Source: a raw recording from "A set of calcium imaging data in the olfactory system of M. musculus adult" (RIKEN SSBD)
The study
In vivo two-photon GCaMP imaging of sensory neurons, their axon terminals in olfactory bulb glomeruli, and mitral/tufted cells, comparing activity during nasal airflow and during odors at several dilutions.

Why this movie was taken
It is one of many recordings in a series comparing continuous with periodic (artificial sniff) airflow; this one is continuous. It shows the olfactory bulb of a living adult mouse, inferred to be mitral/tufted cell dendrites in glomeruli; GCaMP variant not recorded. Odor: valeraldehyde 1:100000; odor, dilution and airflow are inferred from file labels, and the odor itself may be pulsed. Stimulus times are not recorded; the first of six presentations is inferred to start at about 48 s, from signal timing in sampled trials of the series. Both panels show the same 509 x 24 µm strip. Top (gray): lightly smoothed fluorescence, brighter with higher calcium. Bottom: dF/F against the mean of 41-46 s, 4 µm blur, detector offset not subtracted: black no change, red +30%, yellow +80%, white +150% or more, blue -25%, cyan -50%. 188 frames, 0.106 s apart, each the mean of 3 scans, cover 41.0-60.8 s of a 315 s recording. No motion or bleaching correction; the strip may be uneventful.

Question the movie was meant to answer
Does fluorescence in this strip change around the inferred odor time under continuous airflow, and if so where, when and in which direction?

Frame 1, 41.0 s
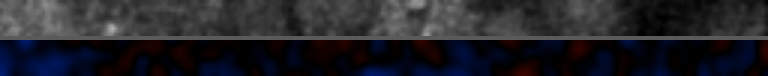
The tissue is the glomerular layer of a living mouse's olfactory bulb, where mitral and tufted cells probably carry the GCaMP. Each of these output neurons normally sends an apical dendrite into one glomerulus. There it receives glutamate from the axons of sensory neurons sharing a single odorant receptor, while periglomerular and short-axon cells shape or suppress its response. Depolarization opens calcium channels and receptors in the dendritic tuft, so GCaMP fluorescence reports excitation with a lag, and a fall below baseline can report the silencing of ongoing firing.

The experiment asks whether dilute valeraldehyde drives or suppresses these tufts when air flows steadily. Steady flow removes the rhythmic sniff drive that, in other work, helps synchronize input; airflow itself can also excite sensory neurons mechanically.

At 41.0 s, about 7 s before the inferred odor, the dendrites appear to be at rest. Resting fluorescence is uneven, with brighter neuropil patches, probably tufts, a few compact bright spots, and a dim gap that may be a vessel or unlabelled tissue. Deviations from baseline are weak, patchy and of both signs. The only one to fill a glomerulus-sized domain is a dip of about 5% in the tufts at the strip's far end; small spontaneous fluctuations or noise could explain it.

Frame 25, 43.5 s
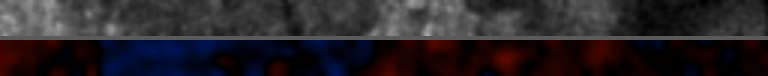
The dendrites are still in their pre-odor state, but weak, brief fluctuations now involve whole patches of neuropil. Around 41.8 s, fluorescence rises by about 6% across two separate domains, the bright central neuropil and a dimmer stretch whose rise stops sharply at a neuropil edge. The central rise is over by 42.0 s, when the dimmer stretch peaks near 8%; the neuropil beside the dim gap rises 8-10% only at 42.1-42.2 s, and all are back near baseline by 42.3 s. By 43.5 s the dimmer stretch sits slightly below baseline while the bright neuropil and that beside the gap sit slightly above.

Photon noise alone explains such patch-sized changes poorly, so spontaneous activity now deserves more weight than at 41.0 s. In other work, external tufted cells burst spontaneously and rhythmically and confine their tuft to one glomerulus (PMC5776129), and gap junctions and shared glutamate help synchronize dendrites within a glomerulus; something similar probably acts here. Landmarks stay in place sideways, and because the domains peak one after another, a single axial shift fits less well. Nothing is sustained, and the inferred odor is still more than 4 s away, so these swings set the background any odor response must exceed.

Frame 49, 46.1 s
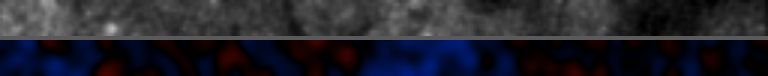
The dendrites remain at rest before the inferred odor, with glomerulus-sized patches fluctuating around baseline and none settling into a new state. The bright central neuropil drifts from slightly above baseline at 43.5 s to slightly below, is slightly raised at 45.7-45.8 s, and then dips by about 7% at 46.1 s. The neuropil bordering the dim gap reverses sign between 44.4 and 44.6 s and again by 45.1-45.2 s. At 44.4 s one domain rises about 4% while its neighbours fall, with the change stopping near a neuropil border.

The domains fluctuate almost independently of each other, whereas the two patches beside the gap rise and fall together (correlation about 0.87 since 41.0 s). That argues against a change in overall illumination or one movement shared by the tissue. It fits separate glomeruli with their own spontaneous drive, and suggests that the two patches belong to one glomerulus. Reversals within about 0.2-0.4 s would require a fairly fast GCaMP, so small local movements remain possible. The latest dip is no larger than earlier swings, so it is not evidence of inhibition unless it persists.

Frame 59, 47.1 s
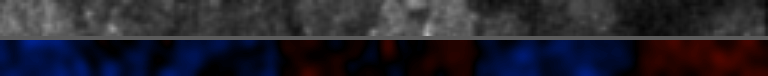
The dendrites are still in their pre-odor state, and the dip in the bright central neuropil was not lasting inhibition: it had weakened by 46.3 s and turned to a slight rise by 46.4 s. The neuropil at the strip end farthest from the dim gap rises about 5% at 46.3-46.4 s, then falls to about 7-9% below baseline by 46.9-47.1 s. The domain beside the central patch brightens by about 8% at 46.8 s, and the central patch does the same at 46.9 s.

Several of these changes stop at neuropil borders, which fits separate spontaneous drive to neighbouring glomeruli. At 47.1 s, the dim gap and the neuropil beyond it rise together by about 5% as the neuropil on the gap's other side falls by about 6%. Few tufts seem to lie in the gap, so this shared rise could be out-of-focus light or slight axial movement. The two sides have not been opposed in general since 41.0 s, however, so chance is also possible. With odor inferred about 1 s away, only a change that persists would stand out.

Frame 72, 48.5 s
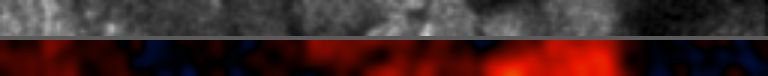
The first change to stand clear of the resting fluctuations is a probable excitation of the dendritic tufts between the central neuropil and the dim gap. This neuropil hovers around baseline until 48.4 s, and by 48.5 s is about 20-28% above it, more than twice the largest earlier swing. The rise stops sharply at the gap, and the neuropil beyond stays near or slightly below baseline, so axial movement or a general brightness change explains it poorly.

Sensory axons responding to valeraldehyde are probably releasing glutamate onto these tufts, letting calcium enter. Two brighter patches rise together, and since they also fluctuated together at rest they are probably one glomerulus. The onset suits odor at about 48 s, but that time is itself inferred from such signals, and a spontaneous burst remains possible until the rise persists.

The central neuropil, the darker domain beside it and the strip's far end rise by only about 10%, at the upper edge of their earlier range. No clear inhibition accompanies the rise.

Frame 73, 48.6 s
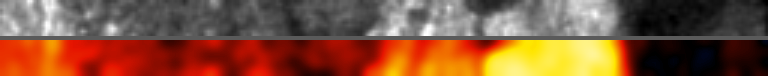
Excitation of the tufts beside the dim gap is accelerating and now spreads to other glomerular territory. In about 0.1 s these tufts go from roughly 20-28% to 80-110% above baseline, far beyond any earlier swing, making a spontaneous fluctuation less likely. The two patches rise almost uniformly within sharp borders, which favours one glomerulus whose tufts share the same receptor input, with glutamate spread and gap junctions probably helping to even out the response.

The central neuropil and the strip's far end now clearly join, reaching about 40-60% in an uneven pattern, so their weak rise at 48.5 s was probably the start of a response. They may receive weaker sensory input or be recruited later; at this sampling the two are hard to separate. The neuropil between them rises only about 15-30%, partly perhaps from out-of-focus light. The gap and the tissue beyond stay near baseline, though unsubtracted offset would mute changes there. No inhibition is evident.

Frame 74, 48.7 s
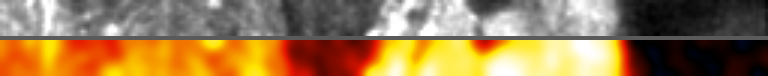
Excitation now recruits a further stretch of glomerular tufts about 0.1-0.2 s after those beside the gap. Most of the neuropil between the strip's far end and the central patch jumps from roughly 15-25% to 45-65% above baseline. That is too abrupt and large for out-of-focus light, so the weak rise at 48.6 s is better read as the start of its own response. Its tufts may receive weaker sensory input that takes longer to bring them to firing as odor builds up, or external tufted cells may relay excitation to them.

The rise stops sharply at a darker domain flanking the central neuropil. This domain stays only about 10-20% up, suggesting a weakly driven glomerulus or sparsely labelled tissue lit by its neighbours. The central tufts roughly double their response to 80-110%, and the tufts beside the gap reach 110-150%, so calcium entry still outpaces clearance. The gap and the tissue beyond remain near baseline, and no inhibition is evident.

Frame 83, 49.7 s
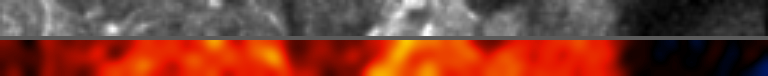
The glomerular tufts now fire in two waves rather than holding one steady response. Calcium peaks around 48.7-48.8 s, with the late-recruited neuropil reaching about 90%, then falls to about half or less by 49.1-49.2 s. A second wave restores the tufts beside the gap first, at 49.3 s; the central tufts recover by 49.4 s and the late-recruited neuropil peaks at 49.5 s. By 49.7 s these regions are down to roughly 30-50%.

The repeated order suggests stable differences in input strength or relay delay between glomeruli. Waves about 0.6 s apart are surprising under steady airflow. These tufts showed no 0.6 s rhythm before the odor, which makes breathing-linked airflow less likely; pulsed odor or recurrent inhibition by local interneurons could pace them. The steep falls suggest a fairly fast GCaMP, making the earlier quick fluctuations more plausible as activity.

The strip's far end responds more weakly the second time, at about 30% against 57%, perhaps through adaptation or inhibition. Tissue beyond the gap stays near baseline apart from a brief rise of about 10% at 49.5 s.

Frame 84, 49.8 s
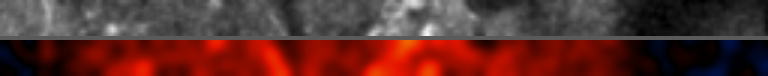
The tufts are coming off their second wave, and the glomeruli let go unevenly. Those beside the dim gap, which fired first, fall from roughly 33-37% to about 14-19% above baseline in 0.1 s. The central tufts still average about 28%, with parts near 40%, and the late-recruited neuropil keeps 15-30%, with a few narrow stretches higher. First in, first out fits a relay or delay between glomeruli, or stronger local inhibition where the drive was strongest, with calcium pumps and exchangers clearing what entered.

The darker domain flanking the central neuropil barely changes, arguing against a uniform dimming. Losing about half the signal per 0.1 s is fast for a GCaMP, but the tufts beside the gap did much the same in the step before, so sustained clearance with a fast indicator fits better than a one-off axial shift.

The strip's far end returns to near baseline, and the tissue beyond the gap sits at or slightly below it; both stay within resting fluctuations, so inhibition is not shown.

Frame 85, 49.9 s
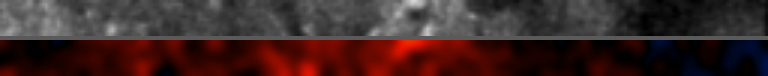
The second wave of excitation is ending, and the tufts beside the dim gap are the first to return almost to rest. They fall from roughly 15-20% to about 0-7% above baseline in 0.1 s, while the late-recruited neuropil drops from about 15-30% to mostly 5-15%. The central tufts dim too, but a core still holds about 25-30%, so the first-in, first-out order continues.

The darker domain flanking the central neuropil now keeps about 10-20%, more than the strongly driven neighbour beyond its dark border. Out-of-focus light from its neighbours should have faded with them, so this domain probably has its own weak, slow response.

Sensory drive has probably lapsed, with local inhibition perhaps hastening the fall while pumps and exchangers clear calcium. The strip's far end holds steady just above baseline as the others fall, arguing against uniform dimming, though local axial movement could still contribute. No glomerulus drops clearly below rest, so inhibition remains unshown.

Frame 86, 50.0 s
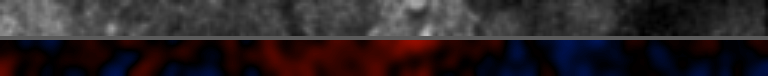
The second wave has now drained from most glomeruli, and the tufts beside the dim gap, first to fire and first to recover, go slightly below rest. Much of their neuropil falls from about 0-7% above baseline to as much as 5-6% below. Periglomerular cells recruited by the strong response may be silencing ongoing firing, or the output neurons may be hyperpolarized after their burst. The dip is still no larger than pre-odor swings, so it counts as inhibition only if it lasts.

The central tufts lose about half their remaining signal, from 25-30% to 12-18% at the core. The darker flanking domain also halves, to about 7%, while the late-recruited neuropil breaks into patches around baseline, which still favours its own slow response. Tissue beyond the gap stays at baseline meanwhile, arguing against uniform dimming, though not against a small axial tilt. No third wave has begun.

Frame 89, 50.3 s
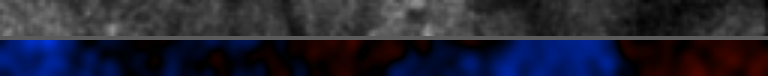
The glomerular tufts beside the dim gap and at the strip's far end now sink below rest together, the best candidate so far for inhibition after excitation. Both deepen over about 0.3 s to roughly 10-12% below baseline, locally about 15%, which is already deeper than any swing before the odor. Periglomerular cells recruited by the two waves may be silencing ongoing firing, or the output neurons may be hyperpolarized after their bursts. The central tufts, last to recover, only settle around baseline, with a mild dip on the side toward the gap. The late-recruited neuropil and the darker domain also stay at baseline.

The tissue beyond the gap rises meanwhile, by about 8% at 50.2 s. Axial tilt could therefore add to the dip, as at 47.1 s. But the two sides of the gap did not oppose each other in general before the odor, and the rise eases by 50.3 s while the dips hold or deepen. Dips confined to particular glomeruli are also hard to get from movement alone.

A third wave would have been due near 50.0 s at the earlier 0.6 s spacing; its absence suggests that the drive has lapsed or is being held down.

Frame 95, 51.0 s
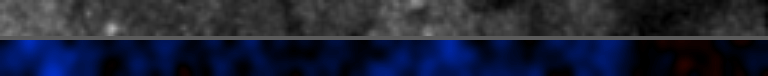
The tufts beside the dim gap and at the strip's far end stay below rest for another 0.7 s, which strengthens the case for suppression after excitation. The central tufts, last to recover, now join them: most of the bright neuropil falls to about 8% below baseline by 50.4 s and reaches about 10-12% down by 50.6-50.8 s. The glomeruli thus roughly repeat their recovery order as they go under. Averaged from 50.2 to 50.9 s, all three lie 8-11% below rest, about two to five times deeper than any equally long stretch before the odor.

Local interneurons driven by the two waves are probably holding back ongoing firing, although hyperpolarization after the bursts or reduced sensory release could also contribute. The tissue beyond the gap returns near baseline at 50.6 s without relieving the dips, so axial tilt explains little of them, and a general focus change should have dimmed the late-recruited neuropil and the darker domain too.

The dip beside the gap eases to about 5-7% by 50.9-51.0 s, while the far end weakens and then deepens again. The late-recruited neuropil hovers around baseline, slipping slightly below only at 51.0 s. No third wave appears.

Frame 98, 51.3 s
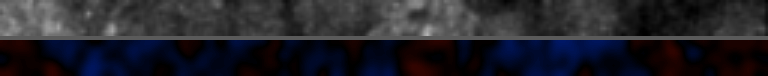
The suppression after the odor response is lifting, glomerulus by glomerulus. At 51.1 s the tufts at the strip's far end and the central tufts recover together, from roughly 10% below baseline to about 3% below. The far end reaches baseline at 51.2 s, and the central tufts at 51.3 s, with part of their core slightly above rest. Those beside the dim gap, the first to go under, are still about 7-8% down at 51.1-51.2 s and ease to about 4% by 51.3 s, while the late-recruited neuropil lies patchily just below baseline.

Inhibition from local interneurons is probably waning at different rates, letting ongoing firing resume. Two glomeruli jump within 0.1 s, however, so a small movement may contribute. Tissue beyond the gap also rises by about 5% at 51.2 s. At 50.3 s it rose while the far end sank, so one simple tilt does not explain both episodes. Whether the recovery lasts cannot yet be told, and the small positive values remain within pre-odor fluctuations and do not show a third wave.

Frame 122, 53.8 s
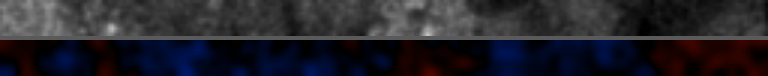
The odor-responsive glomeruli recover at different times, with no third wave. The far-end tufts sink again to about 10% below rest at 51.7-51.9 s and stay some 6-11% down until 53.1 s, returning to baseline by 53.2-53.4 s. The central tufts dip by about 10% at 51.7-51.9 s, ease to within a few percent, dip again by about 8% around 53.1 s and reach baseline or slightly above by 53.8 s. The tufts beside the dim gap, which had led the first suppression, now stay within about 6% of rest.

The far end's spell below rest outlasts anything seen before the odor, which fits interneuron inhibition or reduced sensory drive holding down ongoing firing. The darker domain and the late-recruited neuropil mostly sit at baseline through it, so a general drift in focus is a poor explanation, although a local one cannot be excluded.

At 52.9 s, the late-recruited neuropil rises about 7%, and by 12-20% at the edge where it meets the darker domain's border. It is gone by 53.1 s, so it is probably a local spontaneous burst or movement.

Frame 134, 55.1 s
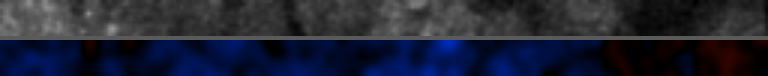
The odor-responsive glomeruli no longer hold a steady suppression; they swing around a level at or slightly below rest. The central tufts lie about 7% below baseline at 54.0-54.2 s, rise to about 6% above at 54.6 s, and sink to about 9% below at 54.9-55.1 s. The tufts beside the dim gap rise only about 3-6% at 54.7 s, when the darker domain and tissue beyond the gap are up by a similar amount. By 55.1 s most glomeruli are about 5-9% down, while tissue beyond the gap is slightly up.

Most of these swings are within the range seen before the odor, so they are better read as a return to spontaneous fluctuation than as renewed inhibition. The shared rise at 54.7 s and the shared dip at 55.1 s could involve slight axial movement. Movement is unlikely to explain everything, because the domains mostly fluctuate separately: the darker domain rises about 8% at 54.1 s as the central tufts lie low. No odor-sized wave appears.

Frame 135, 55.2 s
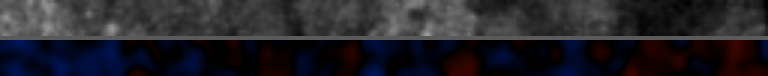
The dip across the odor-responsive glomeruli lifts within 0.1 s, so it was another swing around rest rather than renewed suppression. The central tufts go from roughly 9% below baseline to about baseline, with one small edge patch slightly above. The tufts beside the dim gap and the late-recruited neuropil also return to a patchy mix just above and below rest. Only the far end stays about 4% down.

Release of several glomeruli from interneuron inhibition at once is possible. A small axial shift is at least as likely, because the darker domain, which had not shared the earlier suppression, dipped and recovered with the others. The far end's lag means that any shift was uneven, or that its tufts are still weakly held down. The values lie within the pre-odor range, and no new odor-like wave begins.

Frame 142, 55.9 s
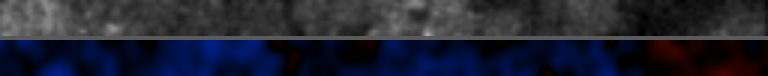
The darker domain flanking the central neuropil probably fires a brief burst of its own. At 55.3 s it jumps in about 0.1 s from baseline to roughly 15% above, about twice its largest pre-odor swing, stopping sharply at its border with the late-recruited neuropil. It is about half as strong by 55.4 s and within background by 55.5-55.6 s. The central tufts join only weakly, at about 5%.

External tufted cells bursting spontaneously, with shared glutamate and gap junctions synchronizing the tuft, could produce this. The sharp border and compact spots that stay in place argue against movement alone, and support this domain being a separate glomerulus rather than one lit by its neighbours. The rise is far smaller than the odor waves in the other glomeruli.

The late-recruited neuropil then lies about 6-7% below rest from 55.6 s through 55.9 s, when the central tufts and those beside the gap are also mildly low. Interneuron inhibition is possible, but tissue beyond the gap rises by 7-10% at 55.4-55.5 s and stays slightly up, so axial movement remains a serious alternative.

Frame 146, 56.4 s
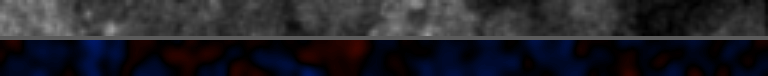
The glomeruli keep moving separately around rest, and the late-recruited tufts come out of their dip first. They go from about 7% below baseline at 55.9 s to about 2% below at 56.1 s and to baseline by 56.2 s, then settle into a weak patchwork. The tufts at the strip's far end and beside the dim gap deepen as this happens, to about 9% and 7% below rest at 56.1 s, and mostly ease by 56.3-56.4 s. The central tufts follow a similar course, from about 7% down to 2% down.

The darker domain stays within about 2% of baseline on average, so its burst at 55.3 s has not been renewed.

Opposite movement in neighbouring territories fits separate spontaneous drive, perhaps with interneuron inhibition holding some glomeruli down. Tissue beyond the gap is still about 5% up at 56.1 s, after the late-recruited tufts have begun to recover, so one simple axial shift explains this poorly; uneven movement remains possible. All values lie within about the pre-odor range, and no odor-like wave begins.

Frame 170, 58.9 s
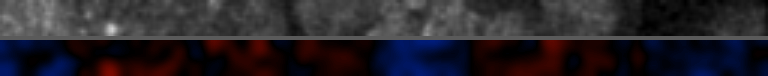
The darker domain keeps bursting weakly and separately, while the other glomeruli only fluctuate around rest without any second odor-like wave. It rises about 10% at 57.6-57.7 s, is back at baseline by 58.0 s, and rises about 10% again at 58.7-58.8 s. Both rises slightly exceed its pre-odor swings and respect its borders, which strengthens the case for a separate, spontaneously bursting glomerulus, probably driven by external tufted cells.

The tufts beside the dim gap rise about 5% at 56.8 s, filling their territory between the central border and the gap, and about 3% at 57.6 and 58.9 s; these are no larger than pre-odor fluctuations. The central tufts swing between about 7% below and 4% above rest. They are low at 58.9 s while both neighbours are slightly up, but in this interval they are not consistently low when the darker domain is raised, so lateral inhibition between them is not supported. The gap and the tissue beyond rise together by about 3-6% at 57.2-57.3 s, perhaps through slight axial movement. The compact spot near the far end brightens about 10% at 58.9 s, through cell-body calcium, noise or refocusing.

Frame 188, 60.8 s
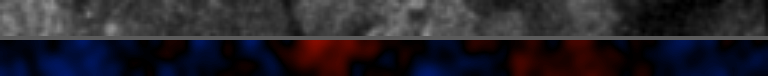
The darker domain flanking the central neuropil becomes active again, in its longest rise since the odor waves although not its strongest. It sits slightly below rest until 59.9 s, begins to rise in part at 60.0 s, and stays about 5-9% up from 60.2 to 60.8 s, with parts near 15-20%; the burst at 55.3 s was taller, at about 15% overall, but much shorter. The rise largely respects the border with the central tufts, which lie only a few percent below rest. A sustained or repeated burst of external tufted cells within one glomerulus would fit.

Elsewhere, the far end and the tufts beside the dim gap reverse sign between moments 0.2-0.3 s apart, and tissue beyond the gap rises about 5% at 59.5-59.9 s, so small movements may still contribute.

Around the inferred odor time, then, the clear change is excitation: two waves at 48.5-49.8 s in several glomeruli, strongest beside the gap and in the central tufts. A smaller fall below rest followed at about 50.1-51.2 s in the tufts beside the gap, at the far end and in the central neuropil, deeper and longer than before the odor. Inhibition would explain it but is not directly reported, and no second odor-like wave appears.

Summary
Each glomerulus pools the axons of sensory neurons sharing one odorant receptor, and these release glutamate onto the apical tufts of mitral and tufted cells, the probable source of the GCaMP signal here. Local interneurons shape the response. From 41 to 48.4 s the tufts stayed near rest, with swings of up to about 10% that were coherent within sharply bordered domains and nearly independent between them, as expected of separate glomeruli. At 48.5 s the tufts beside the dim gap were excited, by about 20-28%, reaching 80-110% above baseline at 48.6 s and 110-150% at 48.7 s. The central and far-end tufts joined by 48.6 s, and the neuropil between them about 0.1 s later. Calcium fell to a trough at 49.1-49.2 s, then a second wave peaked at 49.4-49.5 s, about half as large as the first at the far end. The tufts beside the gap recovered first, by about 49.9-50.0 s, and the central tufts later. The gap-side, far-end and central tufts then fell about 10-12% below rest until about 51.2 s; the far end dipped again until 53.1 s, and afterwards all swung around a level at or slightly below rest. The darker domain flanking the central neuropil rose weakly on its own several times, up to 60.8 s.

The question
Fluorescence changes clearly around the inferred odor time, first upward and then, more weakly, downward. The rise begins at 48.5 s, is unmistakable at 48.6-48.7 s, returns as a second wave at 49.3-49.5 s and is nearly over by 50.0 s. It is strongest in the tufts beside the gap and in the central neuropil, and weaker toward the far end; tissue beyond the gap stays near baseline. From about 50.1 to 51.2 s the tufts beside the gap, at the far end and in the central neuropil fall about 10% below baseline, two to five times deeper than any equally long stretch before the odor, while the late-recruited neuropil and darker domain do not. A recording of the same strip under periodic airflow shows a similar dip beside the gap after its own two waves. Suppression of ongoing firing fits; interneuron inhibition, after-hyperpolarization and reduced sensory drive are not separated, and local movement may contribute. Dips after 53.5 s mostly match the pre-odor range. The movie answers where, when and in which direction, but odor timing and airflow are inferred, and one presentation cannot establish cause.

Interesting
1. Excitation came in two waves about 0.6 s apart despite the inferred steady airflow. The tufts showed no such rhythm before the odor, whereas under periodic airflow most oscillated at that period throughout, so residual rhythmic airflow is less likely than pulsed odor or recurrent inhibition. The waves are near certain, their cause unknown. Record respiration and odor concentration alongside imaging, then block GABA receptors locally.

2. Neighbouring glomeruli kept an order: the tufts beside the gap led both waves of the central and late-recruited neuropil, by about 0.06 and 0.1 s, and recovered before them. The same order appears under periodic airflow. This could reflect input strength, relay through external tufted cells or local inhibition. Confidence is moderate, because lags are at or below the 0.1 s sampling. Use faster line scans over all six presentations and image sensory terminals in the same glomeruli.

3. The darker domain responded only weakly and slowly to the odor but rose by itself by about 15% at 55.3 s, 10% at 57.6-57.7 and 58.7-58.8 s, and 5-9% throughout 60.2-60.8 s. It is probably a separate, spontaneously bursting glomerulus. The central tufts were not consistently low at these times, so lateral inhibition between the two is not supported. Confidence is moderate, as local movement remains possible. Add a calcium-insensitive reference fluorophore, image several depths, and compare no-odor recordings.

